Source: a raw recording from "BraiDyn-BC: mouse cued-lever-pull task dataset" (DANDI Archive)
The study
25 water-restricted, head-fixed mice learned over 15 sessions to pull a lever after a tone for water, while the dorsal cortex was imaged. The same mice were also imaged at rest and, after training, under anaesthesia during sensory stimulation.

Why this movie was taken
It is one of many routine recordings, not chosen for its content. An awake, satiated female (VGluT1-Cre::Ai162, 109 days) was filmed after training day 1, with no tones or rewards and the lever free to pull. GCaMP6s in excitatory neurons reports population calcium through the intact skull, not single cells. Olfactory bulbs top, visual cortex bottom, left hemisphere left. Left panel: blue-excited fluorescence, fixed contrast. Right: blue minus violet dF/F against each pixel's 25th percentile in this clip, -3.9% (black) to +20.7% (white); some blood-flow signal may remain on vessels. 199 frames, 0-59.4 s, 9 raw frames averaged (about 0.3 s each); scale not recorded. Lever pulls: 0.3, 10.9, 13.5, 24.0-24.9, 53.0, 53.7-54.0 s. Lick contacts: 0.7-0.9, 10.9, 53.0-53.6 s. Load-sensor movement (2 s means; 1 = session average) is highest at 52-54 s (2.3), lowest around 18-24 s (0.1-0.2).

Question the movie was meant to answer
How does activity across the dorsal cortex vary over time and between regions in an awake resting mouse, and does it relate to spontaneous movement?

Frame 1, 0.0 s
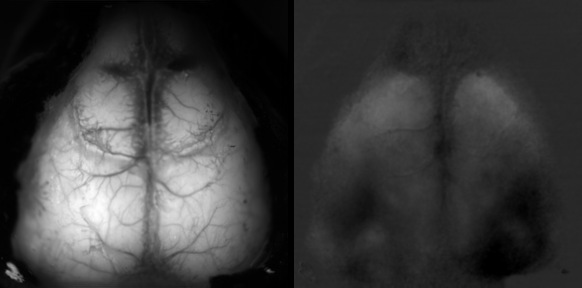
The dorsal cortex of an awake, satiated mouse is being filmed through the intact skull, from frontal motor areas behind the olfactory bulbs, through somatosensory and retrosplenial cortex, to visual cortex. Excitatory neurons here exchange signals within each hemisphere, across the callosum and with the thalamus. When they spike, calcium enters and GCaMP6s fluoresces more; each pixel pools many cell bodies and their processes, and the sensor's slow decay outlasts brief firing. Surface veins and the midline sinus absorb light, so they stand out in the raw image, where brightness mostly reflects expression and illumination rather than activity. With no tones or rewards, the recording asks how ongoing activity is shared between regions, and whether it follows the mouse's own pulls, licks and body movements.

At this moment activity is uneven from front to back. Frontal, presumably motor, cortex is moderately raised in both hemispheres, central and medial cortex sits near its low baseline, and posterolateral cortex falls below it, more extensively on the right. The bilateral frontal pattern suggests shared motor drive, and a lever pull comes 0.3 s later, so this could be preparatory. It could equally be the tail of earlier activity, which one frame cannot separate; uncorrected blood-flow signal may deepen the posterior trough.

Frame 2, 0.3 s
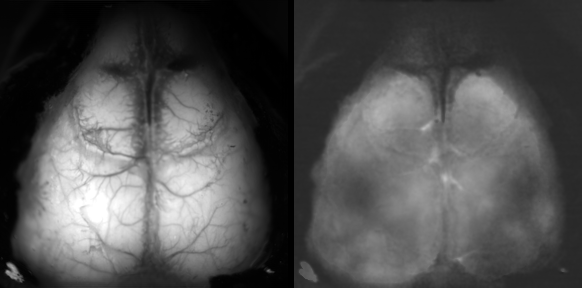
Excitatory activity rises almost everywhere in the dorsal cortex as the mouse pulls the lever. Within one 0.3 s sample, medial, retrosplenial and posterior cortex climb from near baseline in both hemispheres, while frontal cortex roughly doubles, from about 5% to 11% above baseline, and stays among the most active areas. The posterolateral troughs fill in but remain relative lows. In other head-fixed mice, cholinergic and noradrenergic axons across the dorsal cortex become active with whisking and locomotion [PMC10238096]; such arousal signals, thalamic input and motor and sensory feedback would fit a bilateral rise extending well beyond the forelimb areas. The rise also makes a build-up toward the pull more plausible for the earlier frontal signal, though one pull cannot prove it.

Not all of the rise need be neural: the sharp streaks along midline veins probably reflect slight brain movement or blood-volume change. A non-cortical patch beside the left posterior cortex brightens too, but it probably returns light scattered from the cortex next to it, so it cannot by itself tell artefact from activity.

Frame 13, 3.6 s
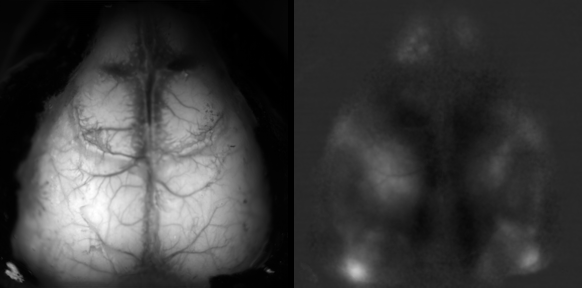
After the pull, the brain-wide rise breaks up into separate regional activity. Frontal cortex falls first, dropping below its low baseline by about 2.1 s, and midline cortex follows. A bilateral somatosensory band, running obliquely from medial limb and trunk areas toward the face areas, stays active and fades more slowly, by 3.6 s more on the right. Sensory feedback from the pull, the licks at 0.7-0.9 s and posture could sustain it, along with slow GCaMP6s decay. The midline vein streaks last only until 0.9 s, so the movement-related vascular signal ends well before the somatosensory band does.

The olfactory bulbs brighten from 0.6 s, peak near 1.8 s and decline, more strongly on the left, about 0.3 s behind the limb areas. Their fine patchiness suggests glomeruli, perhaps driven by sniffing: in other awake mice, sniff bursts raise mitral and tufted cell fluorescence across the bulb even in clean air [PMC3610170]. Visual cortex dips at 2.4 s, recovers, then shows sharp posterolateral foci in both hemispheres at 3.6 s, without a recorded pull or lick; visual input, an eye movement or spontaneous activity could explain them.

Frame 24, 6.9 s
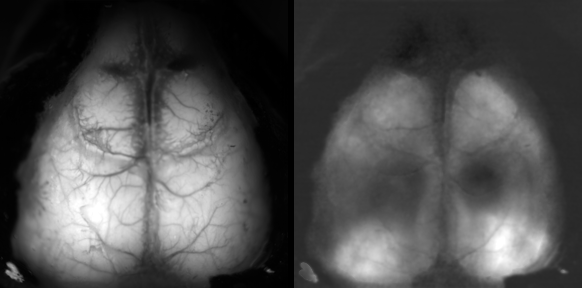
The cortex reverses its pattern: frontal and visual areas become active at opposite ends, while the somatosensory band returns to about baseline, lowest on the right. The visual foci first expand into a bilateral surge at 4.5 s, strongest on the left, when frontal cortex is only slightly raised. The left side fades by 5.4 s, whereas the right spreads and persists, before both sides surge again by 6.9 s. Frontal cortex rises briefly at 4.8 s, after the first surge, dips, then climbs with anterolateral, probably orofacial, cortex to a bilateral peak near 6.3–6.6 s, just before the second. The order between the two ends is therefore not fixed.

No pull or lick is recorded, so an arousal shift, whisking or other facial movement could drive the frontal wave, and visual input or an eye movement the posterior ones; spontaneous activity remains possible. The olfactory bulbs fall below baseline by 4.8 s, perhaps as sniffing input wanes or blood volume increases.

As visual cortex jumps at 6.9 s, frontal cortex falls by about a third and the bulbs stay low, so a uniform illumination or movement error cannot explain the surge.

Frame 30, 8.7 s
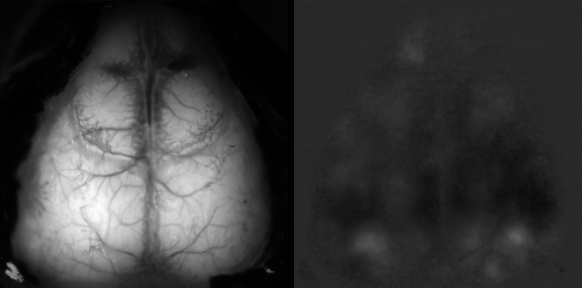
Visual cortex and frontal–orofacial cortex leave their active state separately, after which most of the dorsal cortex returns to its low baseline. The visual surge peaks at 7.2 s, slightly more strongly on the right, then more than halves by 7.5 s. Such a fall is fast for GCaMP6s, so blood-volume change may add to it, but frontal cortex climbs again in the same sample, which argues against a brain-wide artefact. Frontal and anterolateral cortex stay bilaterally raised through 8.1 s, then drain within two samples to near baseline by 8.7 s. The frontal wave lasts more than two seconds, probably driven by arousal or facial movement, since no pull or lick occurs.

At 8.7 s, posterolateral and medial posterior cortex lie below baseline, perhaps through reduced drive or delayed blood-volume change. Small visual foci re-emerge on both sides, but farther forward than those at 3.6 s, so they are probably a different local input or spontaneous event. The left olfactory bulb brightens faintly again from 8.4 s, possibly with renewed sniffing.

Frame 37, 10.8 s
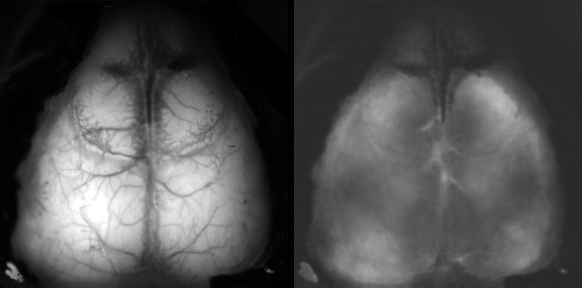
Frontal and anterolateral cortex re-activate bilaterally before the lever pull and lick at 10.9 s, and activity then becomes brain-wide. Beforehand the visual foci vanish by 9.3 s and become troughs by 9.6 s, anterolateral cortex dips, and midline and retrosplenial cortex rise weakly around 9.3 s.

The frontal–orofacial rise begins by 9.9 s and is strong by 10.2 s while the rest of the cortex stays low and the vein streaks are absent, so it is probably neural. It precedes the recorded contacts by up to about 1 s, fitting preparation, arousal or unrecorded facial movement. Visual cortex follows at 10.5 s, more extensively on the left. The same frontal-then-visual order occurred at 6.3–6.9 s without a pull, so it is not specific to pulling and may reflect arousal.

By 10.8 s medial limb and somatosensory areas join in as frontal and visual peaks soften. This sample may include the pull, so motor command and feedback cannot be separated. The vein streaks return, as at 0.3 s, so body movement probably adds a vascular or motion signal near the midline.

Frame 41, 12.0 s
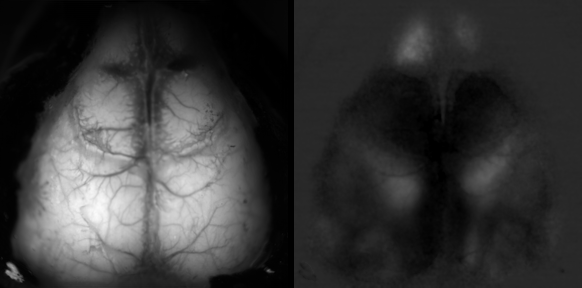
The mouse's cortex passes from the brain-wide, pull-related state to a mainly somatosensory one, repeating the sequence seen after the first pull. At 11.1 s the medial limb and trunk areas sharpen and brighten in both hemispheres just as the vein streaks vanish, so this rise is probably neural and reflects feedback from the pull and postural adjustment. Visual cortex also forms bilateral foci, which fade by 12.0 s. The oblique somatosensory band fades more slowly, its medial ends still standing out at 12.0 s, perhaps prolonged by GCaMP6s decay.

Frontal–orofacial activity drains first, reaching baseline or below by 11.7 s and falling further, with midline cortex, by 12.0 s. Motor drive or arousal probably ends, but such a fast, deep undershoot may also include a delayed blood-volume increase, which would absorb light.

The olfactory bulbs brighten from 11.1 s and peak at 11.7 s, more strongly on the left, while the cortex dims. This second post-pull occurrence, again just after the limb peak, fits movement-linked sniffing, although breathing was not reported.

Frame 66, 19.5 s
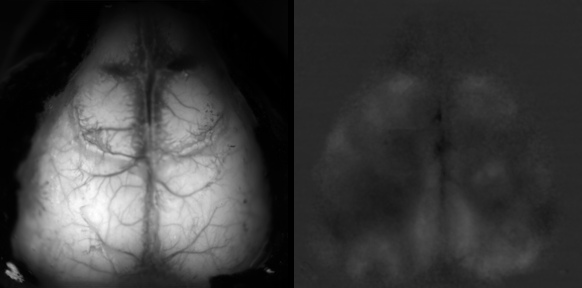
The cortex goes through another pull-related sequence, then stays regionally active as the mouse becomes still. At 13.2 s, just before the 13.5 s pull, visual and posterolateral cortex are strongly active while anterolateral cortex is deeply low, so the frontal–orofacial lead seen before the previous pull is not a consistent precursor; frontal cortex becomes active only in the sample holding the pull.

The limb areas peak at 13.8–14.1 s and the olfactory bulbs at 14.4 s, a third post-pull occurrence that supports sensory feedback and sniffing. Nearly the whole cortex is below baseline at 15.6 s, deepest in visual areas, probably through reduced drive plus delayed blood-volume increase. A brain-wide rise with vein streaks follows at 16.2 s without a recorded pull, and the limb areas, then the bulbs at 17.1 s, brighten after it, so a smaller body movement can probably start the same sequence.

As movement falls to its minimum, right visual cortex stays raised from 15.9 s while the left is mostly near or below baseline until both surge at 18.6 s, stronger on the right. Frontal cortex pulses at 17.7 and 18.9 s, and paired retrosplenial strips peak at 18.9 s and linger at 19.5 s. Eye movement, visual input or internally generated activity could be responsible; awake mice show retrosplenial resting-state networks [PMC5648115].

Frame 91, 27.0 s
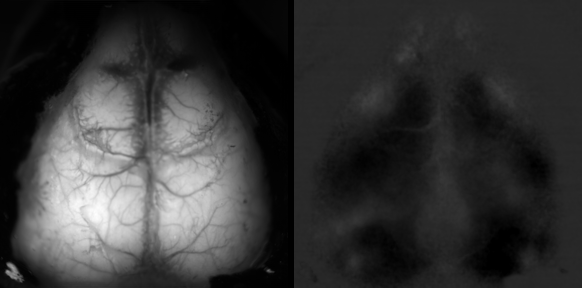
Visual and frontal cortex activate in turn while the mouse is nearly still, showing that neither needs a pull or much body movement. Frontal cortex is raised at 20.1–20.4 s, and visual cortex surges in both hemispheres by 20.7 s, with retrosplenial cortex joining more weakly. A second visual surge at 22.2–22.5 s, strongest on the left, rises while frontal cortex is near baseline, and frontal and anterolateral cortex activate only from 22.8 s. The order thus reverses within about two seconds, which fits partly separate drives, such as visual input or eye movement behind one and arousal or facial movement behind the other, better than a wave spreading one way.

The frontal wave is strong by 23.4 s and peaks at the 24.0 s pull while visual cortex sinks below baseline. This resembles 10.2 s and fits preparation, although 6.3 s and 13.2 s show such a lead is neither specific to pulls nor always present.

During the sustained pull, at 24.6–24.9 s, activity spreads and peaks in paired medial limb and trunk areas, probably through motor command and feedback. The olfactory bulbs peak at 25.2 s, more so on the left, as frontal cortex drains; by 25.8 s frontal cortex is deeply low, and by 27.0 s the somatosensory and visual areas follow. Vessels stand out against these troughs, suggesting that blood-volume change deepens them.

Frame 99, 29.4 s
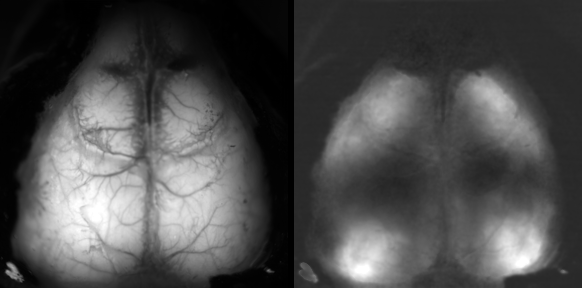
The cortex climbs out of its post-pull trough and again activates frontal, then visual areas, without a recorded pull or lick. Recovery starts unevenly: left visual cortex is above baseline at 27.3 s while the right is still deeply low. Retrosplenial and midline cortex rise at 27.9 s, but bright midline veins overlie them, so a vascular or motion signal probably contributes; the rise has largely faded by 28.2 s.

Frontal cortex begins rising at 28.5 s, slightly more on the right, and by 29.1 s is strongly active with anterolateral cortex on both sides. Visual cortex surges only at 29.4 s, when the limb areas and olfactory bulbs stay at baseline; a uniform artefact cannot explain such localized peaks beside low central somatosensory cortex.

This repeats the frontal-then-visual order of 6.3–6.9, 10.2–10.5 and 20.1–20.7 s, suggesting a recurring state, perhaps arousal with facial or eye movement, although visual cortex led at 4.5 and 22.5 s. The quiet limb areas fit the absence of a pull.

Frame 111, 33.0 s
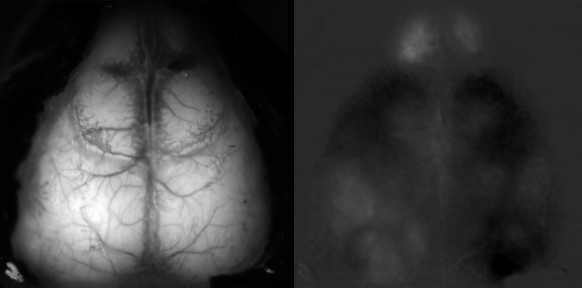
The cortex holds its frontal–orofacial activity for about 3 s, then passes from a frontal–retrosplenial state through a brief brain-wide rise into a widespread trough, without a recorded pull or lick. Visual cortex instead pulses: it collapses by 30.0 s, rebounds at 30.3 s, more on the left, and is low again by 31.2 s, while frontal cortex climbs to its own peak at 30.9 s.

At 31.2–31.8 s, paired retrosplenial strips are active alongside frontal cortex while the right visual area falls well below baseline. This selective pairing is probably neural and could reflect long-range frontal–retrosplenial coupling, or shared thalamic or arousal drive.

At 32.1 s limb, trunk and lateral cortex join in as midline vein streaks reappear. The load sensor averages 1.6 for 32–34 s, as high as around the sustained pull, so the mouse probably moves its body without pulling the lever. Frontal and retrosplenial activity drains by 32.7 s, leaving weak somatosensory activity, including a right limb-area focus. The olfactory bulbs brighten after the limb rise, peak at 32.7 s and by 33.0 s are the most active region, more so on the left. This repeats the post-pull sequence, so it follows body movement rather than lever pulling itself; sniffing could drive its bulb stage.

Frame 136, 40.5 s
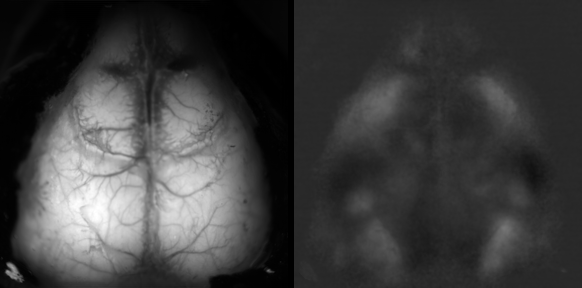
The mouse's cortex reorganises repeatedly without a recorded pull or lick, and its frontal and visual ends can now be fully opposed. At 33.6 s visual cortex surges on both sides while frontal and anterolateral cortex lie deeply below baseline, so a strong visual event needs no frontal lead. By 34.2 s this has collapsed, the olfactory bulbs have faded, and faint paired retrosplenial strips lie between troughs in both visual areas. Both visual areas sink deeply again at 35.4–36.3 s.

At 36.6 s medial frontal, midline and retrosplenial cortex are strongly raised, while left visual cortex stays below baseline. Vein streaks appear, limb areas join at 36.9 s and the bulbs follow at 36.9–37.2 s. The load sensor is slightly above its session average from 36 to 40 s, so a small body movement probably starts this weaker version of the post-pull sequence.

Activity shifts to posterolateral visual cortex at 38.1 s, strongest on the left, then to frontal and most other cortex at 38.7–39.0 s, and is near baseline by 39.3 s. At 40.5 s anterolateral, probably orofacial, cortex and visual cortex are active together on both sides, with small foci in front of the visual areas; medial frontal cortex is quiet and lateral somatosensory cortex low. Whisking, other facial movement or an eye movement could produce this, as could spontaneous activity.

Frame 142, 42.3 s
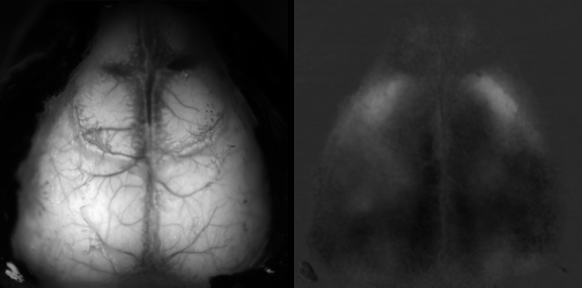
The cortex runs through much of the post-pull sequence without a recorded pull or lick, then re-activates its frontal–orofacial areas alone. At 40.8 s activity becomes brain-wide, strongest anterolaterally, and vein streaks return; load-sensor movement is near its session average (1.1), so a small body movement is likely. As frontal cortex drains, the paired limb and trunk areas and the lateral face areas stand out by 41.1–41.4 s, with a sharp right limb focus. The olfactory bulbs hold a weak, steady signal instead of the clear late rise seen after pulls. Sensory feedback from posture or facial movement would fit, so the cortical order probably follows movement generally rather than lever pulling, while the bulb stage may need stronger movement or sniffing.

Visual cortex stays raised until 41.4 s, then drops with its surroundings into a deep trough by 42.0 s, probably with some blood-volume contribution. Frontal and anterolateral cortex nevertheless climb strongly on both sides by 42.3 s, while medial cortex stays low. This opposition makes renewed orofacial or arousal-related drive likely and a uniform artefact unlikely.

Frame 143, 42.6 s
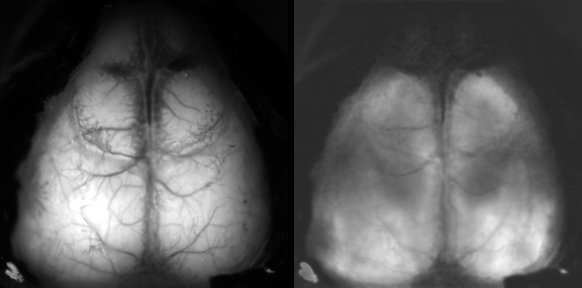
Excitatory activity spreads within one 0.3 s sample from the frontal–orofacial areas to nearly the whole dorsal cortex, peaking in visual cortex on both sides, most intensely at a lateral focus on the right. Medial frontal cortex and the retrosplenial strips rise too, while paired somatosensory areas beside the retrosplenial cortex, probably trunk, and the lateral face areas lag behind. This is another frontal-then-visual sequence, and again no pull or lick is recorded. The short lag fits an arousal shift or facial movement followed by visual input or an eye movement, though spontaneous propagation remains possible, and visual cortex has also surged with frontal cortex low.

The least active cortex also rises, to about 3–4% above baseline, so blood-volume change or small movement could add a broad component to this very fast event. It cannot account for most of it: visual cortex jumps by about 15%, the regional contrast is bilateral, and the olfactory bulbs stay near baseline.

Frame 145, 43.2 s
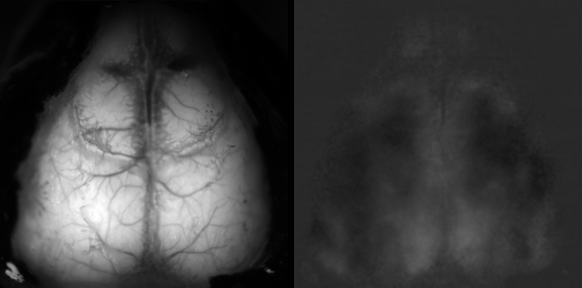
The brain-wide surge collapses within 0.6 s, leaving only weak activity in paired medial posterior areas, probably retrosplenial and adjoining medial visual cortex. Anterolateral and lateral somatosensory cortex drop first: by 42.9 s they are only slightly raised or near baseline, while midline, retrosplenial and visual cortex are still clearly active. By 43.2 s the lateral visual peaks have gone too, and lateral frontal and somatosensory areas lie below baseline on both sides, more extensively on the right.

So steep a fall is fast for GCaMP6s, so a change in blood volume or a small movement may exaggerate it. The remaining medial–lateral contrast is more likely neural, although delayed blood-volume increase could deepen the lateral troughs.

Unlike the post-pull sequences, this surge leaves no lingering limb and trunk band and the olfactory bulbs stay flat. Together with load-sensor movement below its session average (0.7), this argues against strong limb movement and fits a brief arousal, facial or eye-related event.

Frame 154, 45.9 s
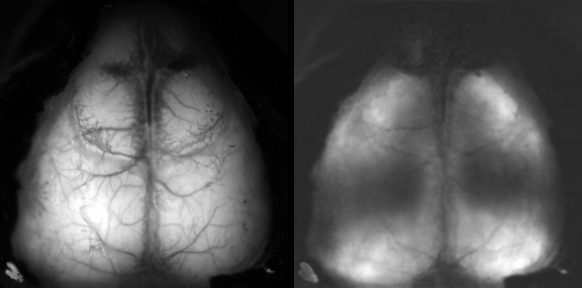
Frontal and anterolateral, probably orofacial, cortex re-activates within 0.3 s of the collapse and stays active on both sides through 45.9 s, while visual cortex pulses. With no recorded pull or lick, sustained arousal or whisking could drive the frontal activity. The 42.6 s surge now looks less like an isolated brief event than one peak in a recurring active period.

Visual foci appear together with the frontal onset at 43.5 s, stronger on the right, so the frontal lead is not fixed. They fade into posterior troughs by 44.1 s. At 44.4 s the paired retrosplenial strips rise weakly with frontal cortex while right visual cortex stays very low and only a small left focus returns. This resembles the 31.2–31.8 s pairing and is consistent with selective frontal–retrosplenial coupling or shared drive.

Visual cortex peaks at 44.7 s, softens, then surges bilaterally again at 45.9 s, perhaps with visual input or eye movements. Load-sensor movement stays below its session average, and central somatosensory cortex and the olfactory bulbs remain low, arguing against strong limb movement and against a uniform artefact.

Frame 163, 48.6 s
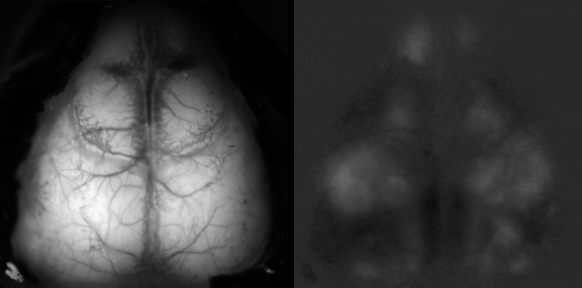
The cortex reaches its strongest visual activity of the recording so far, then leaves its prolonged frontal–visual state and hands activity to the somatosensory areas and olfactory bulbs, again without a recorded pull or lick. Visual cortex peaks on both sides at 46.5 s, about 20% above baseline, while frontal cortex stays high and the limb areas and bulbs stay low. Both ends remain raised at 46.8 s as the central somatosensory trough fills in, and visual cortex has dropped sharply by 47.1–47.4 s. So fast a fall may include blood-volume change.

Frontal cortex fades more slowly, while paired lateral foci, probably face or whisker somatosensory cortex, stand out at 47.4–48.0 s. By 48.6 s weaker somatosensory activity extends medially on both sides and the olfactory bulbs brighten modestly, more so on the left. Whisking and sniffing, which are often coupled in rodents, could explain this face-then-bulb order, although neither was recorded and slow GCaMP6s decay may prolong the somatosensory signal. Load-sensor movement stays below average, so strong body movement is not needed.

Retrosplenial cortex now falls below baseline, so its pairing with frontal cortex at 44.4 s was a passing state; delayed blood-volume increase may deepen this trough.

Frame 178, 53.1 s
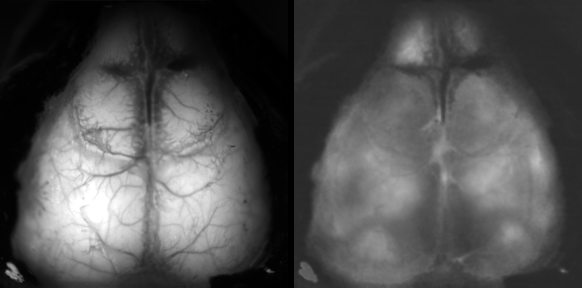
The cortex passes through one more frontal–orofacial episode and a quiet phase before a pull, licks and the session's strongest body movement engage nearly all of it. Visual cortex rises modestly on both sides at 49.5–49.8 s as the frontal episode starts. By 50.1 s frontal and anterolateral cortex are strongly active on both sides, with retrosplenial cortex joining more strongly at 50.4 s, while visual cortex and the right limb–trunk area sink below baseline. This contrast is probably neural, and visual cortex shows no surge in the samples that follow. By 51.6 s most of the cortex is near or below baseline except small bilateral visual foci, and the left olfactory bulb brightens.

At 52.5 s, before the pull at 53.0 s, vein streaks appear, cortex rises broadly and evenly, and the bulbs brighten in both hemispheres. The body movement has therefore probably begun before the lever moves. By 53.1 s paired limb–trunk areas, visual foci and the bulbs stand out above the brain-wide rise. Frontal cortex is only moderately raised and was weak at 52.2 s, so a strong lead is not evident. Motor command, sensory feedback, arousal and sniffing probably combine, but the bright midline veins show that movement adds a vascular or motion signal.

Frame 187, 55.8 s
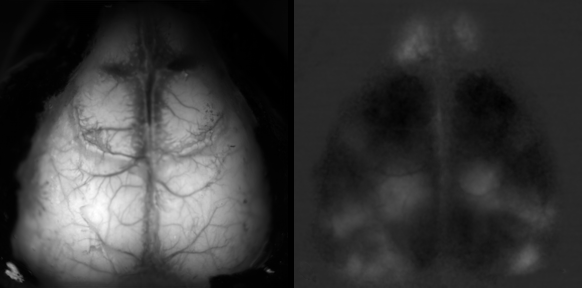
The cortex moves from its brain-wide, movement-related rise into the somatosensory, visual and olfactory phase, then into a deep trough as the pulling and licking end. Around the second pull, at 54.0 s, paired limb–trunk areas reach about 17% above baseline, their highest of the minute so far, and visual cortex intensifies, with a very bright posterolateral focus on the right. Limb feedback would fit the first, and visual input, eye movement or arousal the second. Midline veins turn from bright to dark as these areas strengthen, so simple brightening from movement does not explain them.

Frontal cortex drains first, reaching baseline in its lateral part by 54.6 s and falling below it by 55.2 s. The left olfactory bulb is brightest at 54.3 s, one sample after the limb peak, again fitting movement-linked sniffing. The slower decline of limb and visual areas probably includes GCaMP6s decay. By 55.8 s the right limb focus, parts of the oblique somatosensory bands, visual foci and weaker bulbs remain above a bilateral trough, deepest frontally. Reduced drive plus delayed blood-volume increase could produce that trough.

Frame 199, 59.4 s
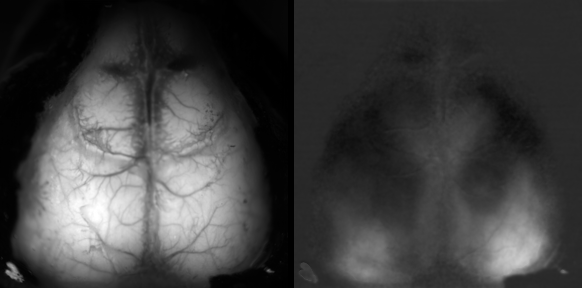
The cortex recovers from its post-pull trough one region at a time and ends the recording with a bilateral visual surge, without a recorded pull or lick. Visual and posterolateral cortex lead by 56.4 s as the olfactory bulbs fade and anterolateral cortex stays low. By 57.6 s frontal cortex is raised on both sides while visual cortex is in a deep trough; this opposition is too regional for a uniform artefact. Paired retrosplenial strips join medial frontal cortex at 58.2 s, as lateral frontal cortex fades, another passing pairing that fits long-range coupling or shared thalamic or arousal drive.

Visual cortex then climbs from 58.5 s alongside a brief frontal rise, and is strongest and farthest forward on the right at 59.4 s, as anterolateral cortex sinks. This resembles the 13.2 s pattern before a pull, but visual input, an eye movement or spontaneous activity could produce it. Across the minute, limb and bulb activity rise and fall with the load sensor in its 2 s means (correlation about 0.5–0.6), whereas frontal, retrosplenial and visual activity do not clearly follow it and recur without recorded pulls or licks.

